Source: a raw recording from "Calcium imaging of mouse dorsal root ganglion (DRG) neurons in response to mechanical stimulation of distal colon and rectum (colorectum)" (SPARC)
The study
The authors remove mouse colorectum with its spinal nerves and dorsal root ganglia (DRG) still attached, keep them in warm Krebs solution, stimulate the colorectum mechanically and then chemically, and image the ganglia to characterise colorectal sensory neurons and map where they lie.

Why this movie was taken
It is one of many recordings collected to survey responses across ganglia and stimuli; nobody chose it for what it shows. It films a live L6 DRG from a female mouse (16.7 weeks, saline group). VGLUT2 sensory neurons express GCaMP6f (brighter when calcium rises); only a small share of a ganglion's neurons serve the colon. The stimulus, read from the file name, is probably graded colorectal distension (steps from 15 to 60 mmHg); onset times are not recorded. Top: widefield fluorescence, reduced in size. Bottom: the same field, aligned, showing each spot's rise over baseline relative to its surroundings (black none, white 8%), lightly smoothed. It hides field-wide changes; focus shifts, movement or debris can light it up, and rings or crescents are probably dust. 175 frames, 0 to 34.8 s (about 0.2 s apart), one kept in 12, so brief events can be missed. The scale is not recorded, and the record's frame rate does not fit this file.

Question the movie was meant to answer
Do any neurons in this ganglion change their calcium signal during the recording, and if so which, when and how?

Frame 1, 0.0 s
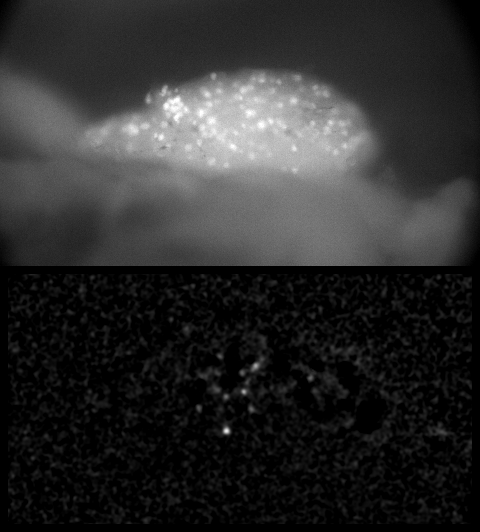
This is an intact L6 dorsal root ganglion, a mound of sensory neuron cell bodies lying between the nerve trunks that carry their axons. Each neuron sends one branch to a peripheral target and another to the spinal cord. In colonic afferents, wall stretch opens mechanosensitive channels at the endings. The resulting spikes travel toward the cord and can invade the soma, where voltage-gated calcium channels open and GCaMP6f brightens within a fraction of a second, then fades more slowly as calcium is cleared. Distension, if that is the stimulus, should therefore pick out the few somata wired to the colon, with high- and low-threshold cells joining at different pressures.

Dozens of VGLUT2-lineage somata already glow at rest, including a tight cluster toward the tapered end. That brightness reflects indicator level, dye-like background and depth as well as calcium, so it does not identify active cells. In the change map, one soma at the ganglion's lower margin stands clearly above its own baseline, and several mid-ganglion spots do so weakly. The marginal neuron may be spontaneously active or recovering from earlier firing; the weaker, patchier group could equally be slight movement or focus drift. Whether they decay will help decide.

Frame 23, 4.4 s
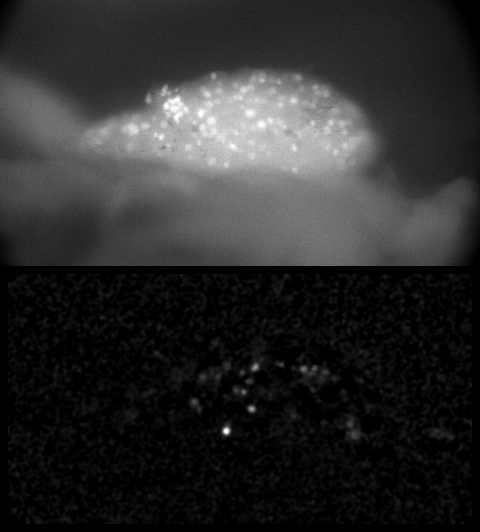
The ganglion rests until about 4.2 s, then probably receives its first distension step. Between 4.2 and 4.4 s the whole ganglion nudges toward its upper edge, by only about 2% of a soma's width, and signals that had been below baseline rise together across the blunt half. The sharpest belongs to an upper-edge soma, which gains about 7% in 0.4 s. Stretch-evoked spikes reaching the soma and opening its calcium channels could do this, whereas so small a shift should barely alter a cell's brightness. With only one onset so far, the reading is tentative.

The neuron at the lower margin keeps its calcium raised throughout, but dips and recovers rather than holding steady. GCaMP6f usually falls within a second or two after a brief burst, so repeated bursts fit better than one burst just before recording.

A mid-ganglion soma brightens over the first second, stays up until about 3.6 s, then dims. It begins to fall before the ganglion moves, so a spike train followed by calcium extrusion and uptake into stores is a better explanation than the shift.

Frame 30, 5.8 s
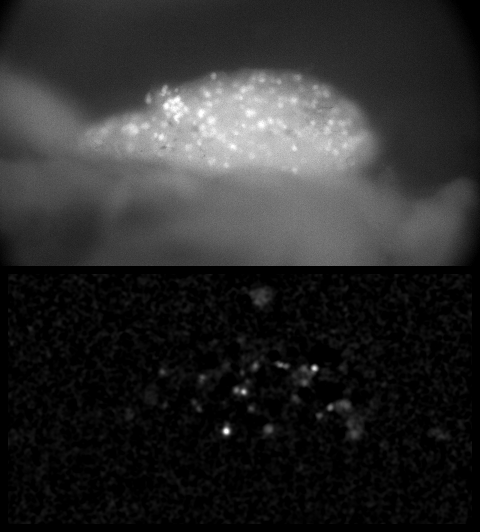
The first distension step is probably under way, and several somata in the blunt half respond to it together. The ganglion holds the position it took at 4.2–4.4 s. The upper-edge soma toward the blunt end gains about 12% over its surroundings within a second and then plateaus, while a soma lower in the blunt end rises with it by about 8%. Sustained firing produces such a plateau once calcium removal balances entry. The shift is only about 2% of a soma's width, and most somata change by less than 1%, so displacement alone explains these rises poorly.

Broader patches at the blunt end brighten on the same schedule. They are wider than one soma, so they may be active neurons lying out of focus, although tilt could contribute there. A close pair of mid-ganglion somata also strengthens slightly, and the soma that was dimming falls almost to baseline.

The diffuse spot drifting in from the bath lies outside the ganglion and is probably debris. The lower-margin neuron stays high, as it was before the step, so its activity need not come from distension.

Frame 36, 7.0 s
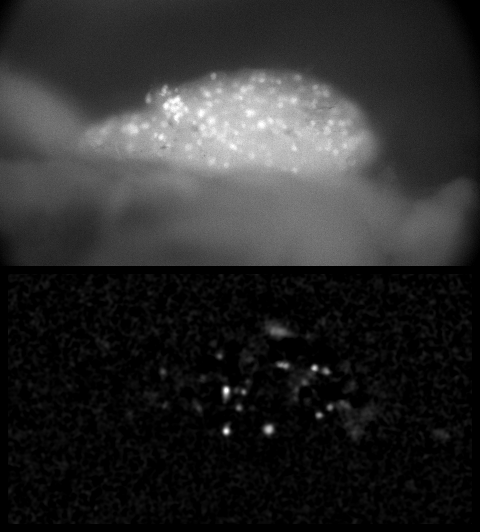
A mid-ganglion neuron, just toward the tapered end from the close pair, gives the sharpest new calcium rise. It is at baseline until 6.4 s, appears at 6.6 s and is among the brightest cells by 7.0 s. Spikes invading the soma and opening calcium channels would produce this fast, local onset. The ganglion is not moving at this moment and the adjacent pair dims slightly, so displacement is unlikely. Its signal is elongated, so a second cell may contribute.

A second soma near the lower margin climbs gradually over the interval, as slower repetitive firing would load it. The upper-edge soma that rose near 4.4 s stays up with the blunt-end soma below it, as afferents firing through a held distension would, and a neighbour joins weakly at 6.8–7.0 s. The original lower-margin neuron remains high.

The mid-ganglion neuron begins about 2 s into the probable step. It could be a slowly recruited afferent, but its late onset fits independent firing at least as well. The bath debris is nearing the upper edge, where it could mimic activity.

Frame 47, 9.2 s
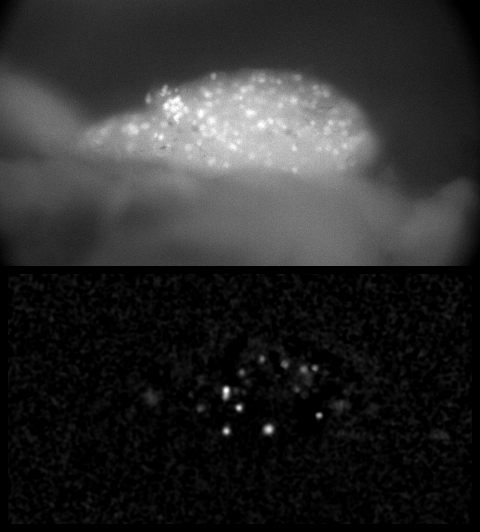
The ganglion stays in its first displaced position until about 8.8 s, then moves back, and the neurons that rose with the step begin to lose calcium. The upper-edge soma toward the blunt end and the soma below it hold their signals to about 8.6 s and weaken by 9.2 s, as GCaMP6f would when distension ends and spiking stops. Another upper-edge soma climbs through the step, reaching its peak near 8.6 s before it too turns down. A brighter spot farther along that edge at 8.0–8.8 s follows the arrival of bath debris, so I would not count it.

Other neurons ignore the release. The mid-ganglion neuron that rose at 6.6 s keeps its calcium high, and the second soma near the lower margin stays up. A soma between them brightens from weak at 7.0 s to clear by about 8.0 s, then levels off as entry and removal balance. The original lower-margin neuron dips near 8.8 s.

A lower-margin soma toward the blunt end flashes: it rises about 10% within 0.4 s near 7.6 s and has largely faded by 8.8 s. That is the shape of a short burst.

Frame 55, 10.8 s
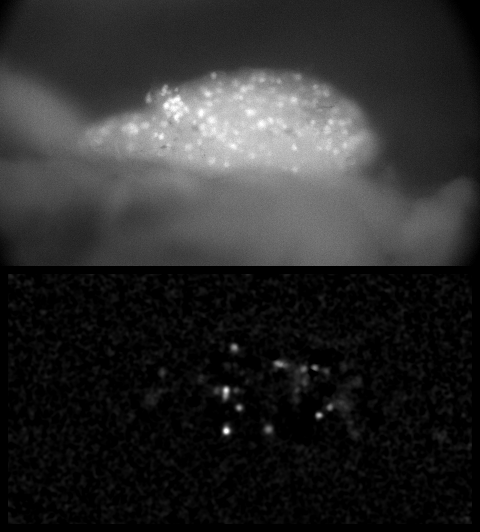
The gap between two distension steps separates two kinds of activity. The upper-edge and blunt-end somata that rose near 4.4 s fall back to baseline over about a second, as indicator calcium does once spiking stops. The broad dark area at the blunt end by 9.8 s is this lost signal. At 10.4–10.6 s the ganglion is displaced again, about four times farther than before, and the same somata rise again within 0.6 s, with the blunt-end patches. Repeated return of the same cells, with a lag behind the movement, favours stretch-evoked firing.

A second group does not follow the steps. The lower-margin neuron nearer the tapered end regains its signal by about 9.8 s and stays bright, while its neighbour fades from about 9.6 s to roughly half by 10.8 s. The elongated mid-ganglion neuron remains high. Ongoing or unrelated firing explains these better than distension.

Near the upper edge, toward the tapered end, another soma starts to rise by 9.8 s and jumps at 10.6 s. It may respond to the stronger step, but it began slightly early.

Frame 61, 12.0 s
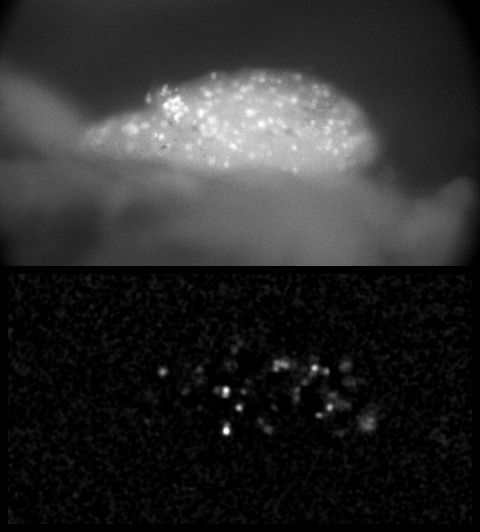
The second distension step is probably held throughout this interval, and responding neurons encode it in different ways. The upper-edge soma toward the blunt end plateaus, as steady firing would produce. The soma in the blunt end below it, now brighter than its neighbour, peaks by 11.2 s and begins a slow decline, as an adapting afferent might. A soma beside the tapered-end cluster strengthens from weak to clear, and the broad blunt-end patch builds with it. In published recordings of this preparation, stretch-sensitive afferents differ in threshold, and 30 mmHg and above is noxious [PMC6513768], so the second step may be recruiting less sensitive cells.

The upper-edge soma that emerged around 10 s fades from 11.2 s, although the ganglion keeps its displaced position. A short burst followed by calcium clearance explains this better than movement.

The lower-margin neuron nearer the tapered end stays high, and its neighbour keeps fading, as their firing appears unrelated to the step. The elongated mid-ganglion neuron remains bright. A weak lobe beside it is probably a separate soma.

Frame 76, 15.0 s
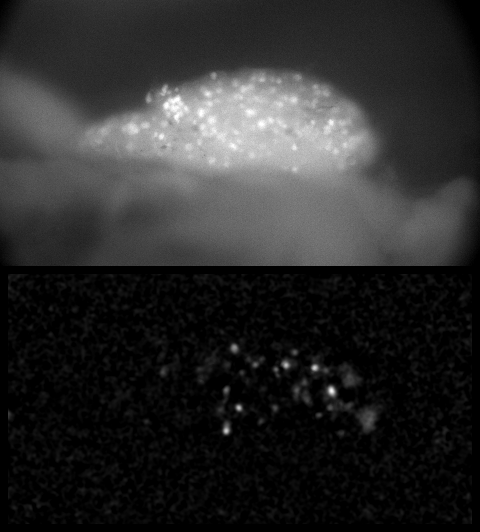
Through the rest of the second step, a blunt-end soma gives the clearest rise, while the mid-ganglion neuron that rose at 6.6 s loses its signal. The ganglion holds its position, so neither change needs displacement. The blunt-end cell starts as a weak glow at 12.4–13.0 s, becomes compact by about 13.6 s and is among the brightest by 15.0 s. Repetitive spiking would load its calcium over these 2 s, though an onset 2 s or more into the step does not tie it clearly to distension.

The mid-ganglion neuron stays bright until about 13.0 s, then roughly halves by 14.0 s and is a thin remnant by 15.0 s, as pumps and stores clear calcium when firing slows or stops.

The lower-margin neuron nearer the tapered end dips at 13.0–13.6 s, recovers by 14.4 s and weakens again, a pattern of separate bursts rather than tonic firing. The lower-margin soma toward the blunt end flashes again near 12.2 s and decays within about 1.5 s.

The upper-edge soma toward the blunt end holds its plateau. The soma beside the tapered-end cluster fades moderately, as an adapting afferent might.

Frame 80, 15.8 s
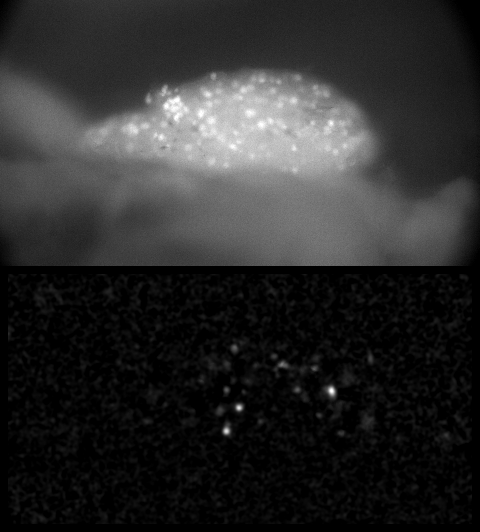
The second distension step ends at about 15.3 s, and the neurons that followed it start to clear their calcium. The ganglion moves most of the way back between 15.2 and 15.4 s. The upper-edge somata, the soma beside the tapered-end cluster and the broad blunt-end patch fade mainly from 15.4 to 15.8 s, after most of the movement. That lag is what GCaMP6f should show when afferents stop firing together. A change of position alone should have dimmed them immediately. The patches, though wider than one soma, share the lag, so out-of-focus active neurons are a reasonable explanation for them.

Against this fading, the blunt-end soma that rose from 12.4 s keeps climbing to about 15.6 s. Because it ignores the release, its firing is probably not driven by this step. The soma above the lower-margin neuron also stays up or strengthens slightly, while the lower-margin neuron itself fluctuates below its earlier level. The mid-ganglion neuron stays a faint remnant. No new cell is clearly recruited.

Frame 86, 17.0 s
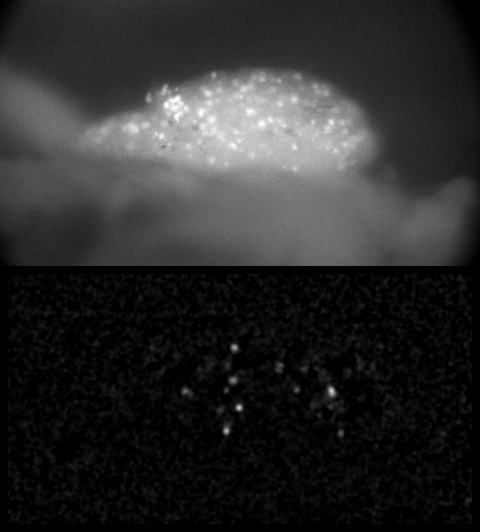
The ganglion is probably between distension steps, so what remains lit is mostly activity that does not need stretch. It lies almost at its resting position from 15.8 to 16.8 s. The upper-edge soma toward the blunt end and the soma below it complete their fall to baseline by about 16.4 s, and the broad blunt-end patch disappears, leaving the dark area there. The neurons that followed the step are therefore quiet.

The blunt-end soma that rose from 12.4 s dims, as slower firing and calcium clearance would produce. Mid-ganglion, a soma beside the faint remnant emerges by about 16.4 s and strengthens to 16.8 s, while the remnant barely changes. Calcium entry during a short spike train could do this locally. A weaker spot below the tapered-end cluster follows at 16.8–17.0 s, too recent to judge.

The lower-margin neuron peaks near 16.4 s, then dims, as it has between earlier bursts. The soma above it stays nearly steady.

The ganglion is displaced again by 17.0 s, about twice as far as in the previous step, too late for calcium to have followed fully.

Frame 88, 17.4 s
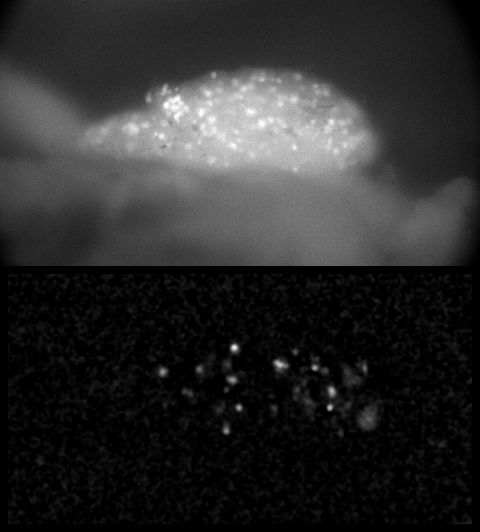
A third, stronger distension step probably begins, and afferents respond together. The ganglion jumped toward its upper edge by 17.0 s, by roughly a sixth of a soma's width, and over the next 0.4 s somata strengthen along the upper edge, beside the tapered-end cluster and at the blunt end. The upper-edge soma toward the blunt end and the soma below it repeat their earlier rises, and they keep rising after the movement is complete. That lag fits spikes opening somatic calcium channels better than a shift, which should act at once. The first of them climbs no higher than it did in the weaker steps, although the displacement is much larger, so its signal does not measure movement.

The glow at the blunt-end border is broader than a soma. It follows the same schedule and may be neurons responding out of focus.

The lower-margin neuron and the soma above it dim slightly, outside this pattern. The mid-ganglion soma from 16.4 s persists and begins to elongate, but the spot below the cluster fades, so I no longer count it as a candidate.

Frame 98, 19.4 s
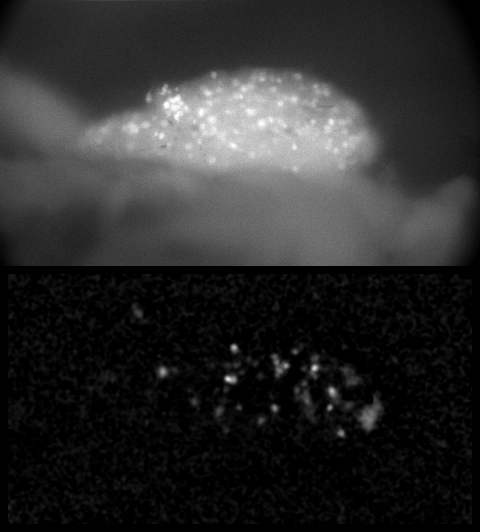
The third distension step is probably held, and neurons respond to it with different profiles. The upper-edge soma toward the blunt end keeps a level plateau, as sustained firing would. The soma below it, toward the blunt end, declines from its peak, as an adapting afferent would. A lower mid-ganglion soma climbs gradually, so its firing may build slowly. The elongated upper-edge signal becomes three-lobed because neighbouring somata follow different courses: one peaks and fades while the next keeps rising. The ganglion scarcely moves during all this, so one shift cannot explain it. The glow at the blunt-end border widens and probably mixes several out-of-focus cells.

The lower-margin neuron, raised for most of the recording so far, fades over 2 s to almost baseline, and the soma above it also weakens. Slowed spiking would let pumps and stores clear calcium over this time.

Mid-ganglion, the signal that began near 16.4 s is joined by an adjoining soma from about 17.2 s, which makes it look elongated. A lower-margin soma toward the blunt end, which has flashed before, brightens by 18.8 s. The new smear in the bath is probably debris.

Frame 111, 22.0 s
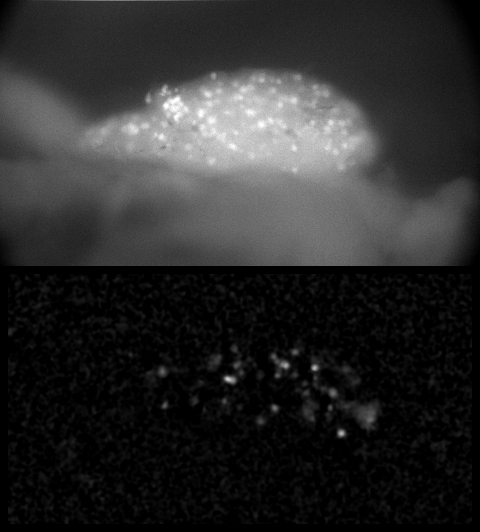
The third distension step continues to about 22.0 s, with responding neurons still divided between steady and changing signals. The upper-edge soma toward the blunt end stays on its plateau, and the lower mid-ganglion soma has built up its calcium, as sustained firing would allow. The ganglion holds position until the last frame, when it starts to move back, so the many different courses here are not one shift.

The lower-margin soma toward the blunt end strengthens while staying compact and is among the brightest cells by 22.0 s. It flashed at several earlier times, both within and between steps, so this is probably a longer bout of the same intermittent firing rather than a new response to stretch.

An upper-edge soma toward the tapered end rises to a peak near 20.2 s and then fades almost to baseline, as a burst followed by clearance would. The elongated mid-ganglion signal stays high, its two adjoining somata having risen at different times. A blunt-end soma dims by 20.8 s and partly returns by 22.0 s.

Bath debris reaches the upper edge near the tapered-end cluster at 20.8–21.2 s, so the brief brightening there is not neural.

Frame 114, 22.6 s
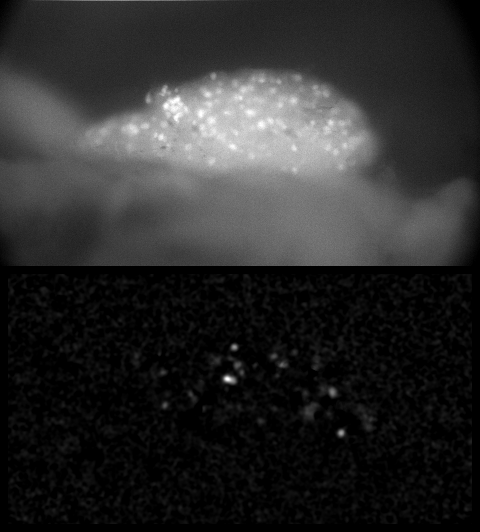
The third distension step has probably ended, and the neurons that followed it lose calcium together while others keep theirs. The ganglion covers most of its return by 22.0 s. The upper-edge soma toward the blunt end, the lower mid-ganglion soma, the soma beside the tapered-end cluster and the blunt-end border patch then weaken between 22.0 and 22.6 s. The fall lags the return by about half a second, as indicator calcium clearing after spiking stops would. Position alone should act without delay. The patch is broader than any soma but shares this timing, as several unfocused neurons would.

Against this fading, the elongated mid-ganglion signal brightens slightly, and the blunt-end soma and the compact lower-margin soma near it dim little, if at all. Their firing seems independent of the step, since it continues after release.

An upper-edge soma above the elongated signal brightens abruptly at 22.6 s. This is the cell that burst near 10.6 and 20.2 s, and it probably fires again here in the absence of stretch.

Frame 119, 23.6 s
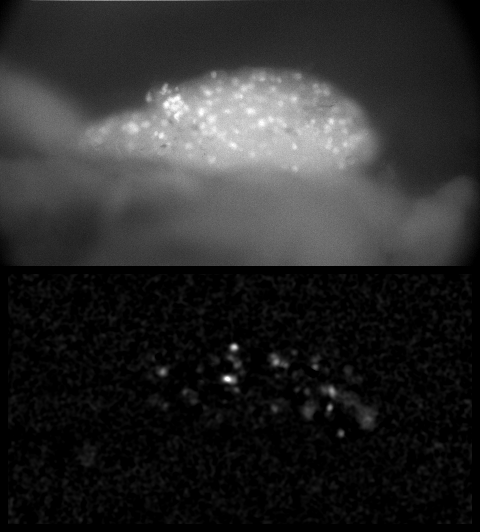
A fourth and strongest distension step probably begins at 23.4 s. The map is fairly quiet until then. The ganglion then moves toward its upper edge by about a quarter of a soma's width by 23.6 s, the largest of four graded displacements. In published recordings the colorectum was distended at 15, 30, 45 and 60 mmHg in 5 s steps [PMC6513768], so this is likely the 60 mmHg step. Somata at the upper edge, in the blunt end and beside the tapered-end cluster start to brighten, with the broad band at the blunt-end border, and much of the 17.4 s pattern recurs. Recurrence of the same cells, beginning as the ganglion moves but not yet complete, fits renewed afferent firing.

The upper-edge soma above the elongated signal was already active before the step and strengthens at 23.6 s. The elongated mid-ganglion signal stays high throughout, independent of stretch. The compact lower-margin soma fades by 23.6 s. Its decline starts just before or around the step, so the end of its own bout and calcium clearance are a likely cause.

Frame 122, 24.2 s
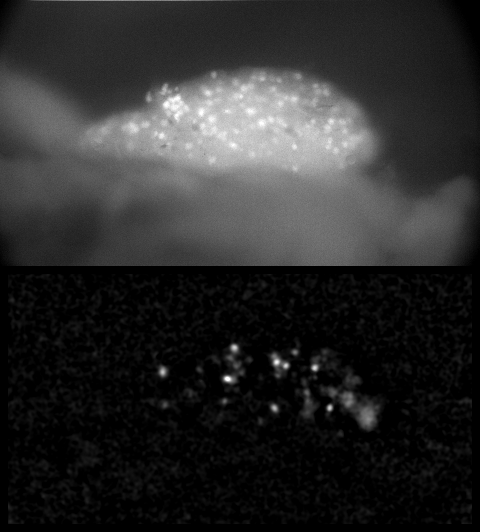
The afferents load calcium as the fourth distension step is held. The ganglion stays at its new position from 23.6 s, yet an upper-edge pair, the soma beside the tapered-end cluster and a lower mid-ganglion soma keep strengthening to about 24.0 s, then change little. Continued rise after the movement has stopped is better explained by spikes and calcium entry than by displacement. One member of the upper-edge pair rises more than in any earlier step, as an afferent that grades its firing with pressure would, while the upper-edge soma toward the blunt end reaches about its usual level, as a cell that saturates at low pressure would. The soma below it at the blunt end peaks near 24.0 s. The border patch brightens on the same schedule.

The compact lower-margin soma fades almost to baseline by 24.2 s, against its neighbours. Calcium clearance after its own bout of firing would do this.

The elongated mid-ganglion signal barely changes, and the upper-edge soma above it stops strengthening and dims slightly, so neither is clearly driven by the step.

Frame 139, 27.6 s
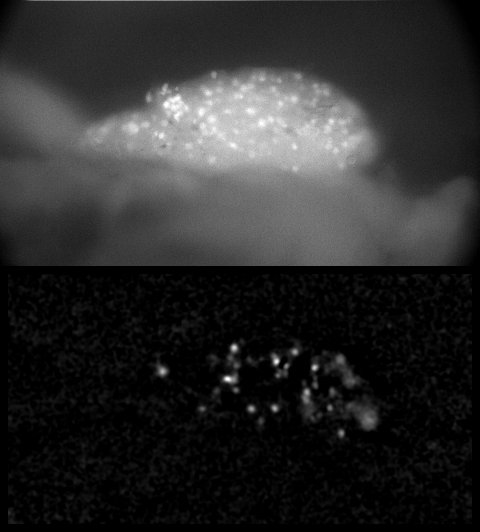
The fourth distension step is held throughout, and the responding afferents settle into distinct patterns. One member of the upper-edge pair keeps a high plateau, where in the two previous steps it mostly peaked and fell, so strong stretch may sustain its firing. The other declines, and the blunt-end soma that peaked near 24.0 s dims gradually, as adapting afferents would. The upper-edge soma toward the blunt end stays level. Since the ganglion barely moves, this divergence reflects the cells rather than position. The broad border patch persists and probably combines several out-of-focus neurons.

A lower mid-ganglion neuron gives the clearest new rise. It is near baseline at 24.2 s, appears faintly at 24.8 s, strengthens to about 26.8 s and then stays up. Repetitive spiking would load calcium this way until entry and removal balance. Starting more than a second after the step, it could be a late, high-threshold recruit or an independent cell. Its neighbour, which followed the step from the beginning, stays nearly steady.

The compact lower-margin soma toward the blunt end, which had faded by 24.2 s, returns at 27.0 s with another burst.

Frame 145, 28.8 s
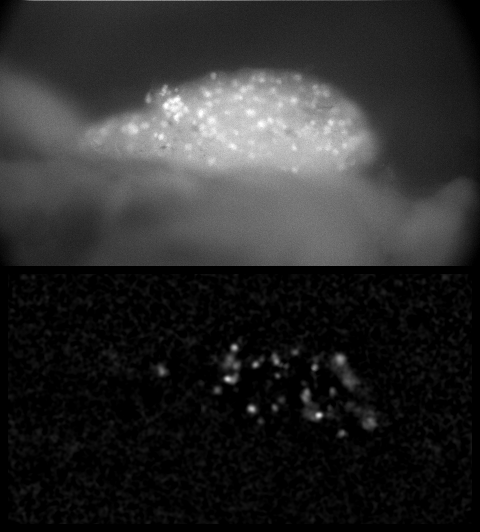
The fourth distension step ends at about 28.4 s, and the neurons that followed it begin to clear their calcium. The ganglion moves back, mostly by 28.6 s and then more slowly. Several upper-edge somata, the soma beside the tapered-end cluster and the broad border patch dim mainly at 28.6–28.8 s, as they did after earlier steps. Silenced afferents would produce this, and neurons lying out of focus could account for the patch.

A neuron toward the blunt end, just above the lower margin, gives the clearest new rise. It is at baseline until 27.4 s, begins to rise at 27.6 s and climbs to rank among the brightest cells by 28.8 s. It starts 0.8 s before the release, while the ganglion is still, and keeps rising through it, so repetitive spiking explains it better than displacement. It was also active from about 5 to 15 s, across rest and distension, so its firing does not follow the steps.

Of the lower mid-ganglion pair, the late-rising cell nearer the tapered end stays bright, while its neighbour weakens with the end of the step. The compact lower-margin soma dims slightly but persists.

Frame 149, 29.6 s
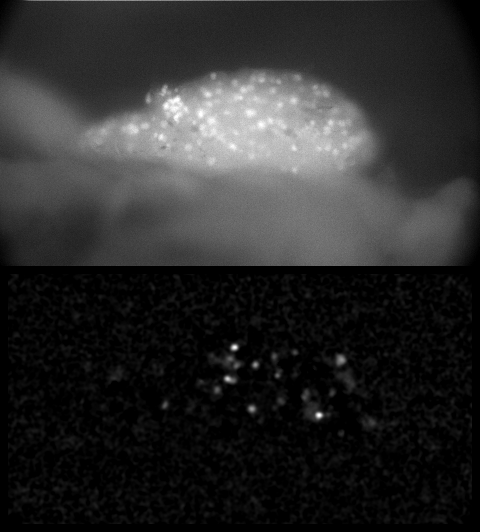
Distension has probably ended, and the afferents that followed it finish losing their calcium while other cells stay active. The broad border patch, the soma beside the tapered-end cluster and the upper-edge soma toward the blunt end dim gradually from 28.8 to 29.6 s, as does the step-following cell of the lower mid-ganglion pair. The ganglion is still easing back over this second, so position may add a little, but most of the fall matches calcium clearance after spiking stops. The compact lower-margin soma also fades, probably as its own bout ends.

The neuron just above the lower margin, which rose from about 27.6 s, stays compact and among the brightest while the diffuse glow around it weakens. That strengthens the case for continued spiking without stretch. The upper-edge soma above the elongated mid-ganglion signal brightens again over 29.0–29.4 s and then holds, in another of its bursts. The elongated signal itself changes little.

A faint spot below the tapered-end cluster appears at 29.4–29.6 s. It lies among bright cells and a dark fleck, so a small shift could create it.

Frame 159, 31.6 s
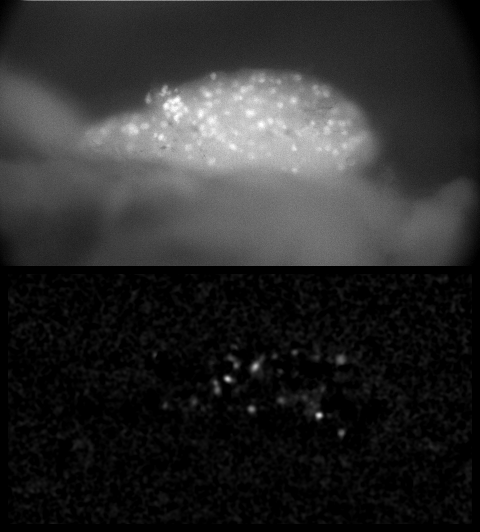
With the ganglion back at rest, the neurons that followed distension stay quiet, and what remains is activity that does not need stretch. The border patch has almost gone by 31.0 s. The neuron just above the lower margin stays compact and bright, which strengthens the case for continued spiking. Nearby, the lower-margin soma that had faded by 29.6 s becomes distinct again from about 30.6 s and strengthens by 31.6 s, continuing its pattern of intermittent bursts.

The upper-edge soma above the elongated mid-ganglion signal fades to almost nothing by 31.6 s. Calcium clearance after a spike train fits, since the ganglion hardly moves from about 30 s and the patch had already faded with the end of the step.

A mid-ganglion soma beside these cells blurs, then brightens into a streak, mainly by 31.6 s. It is the cell that was bright in the first 4 s. Renewed firing could explain its return at rest, but its uneven shape suggests overlap with a second cell or a slight focus change. The dark area widening toward the blunt end mainly reflects responders that have fallen silent.

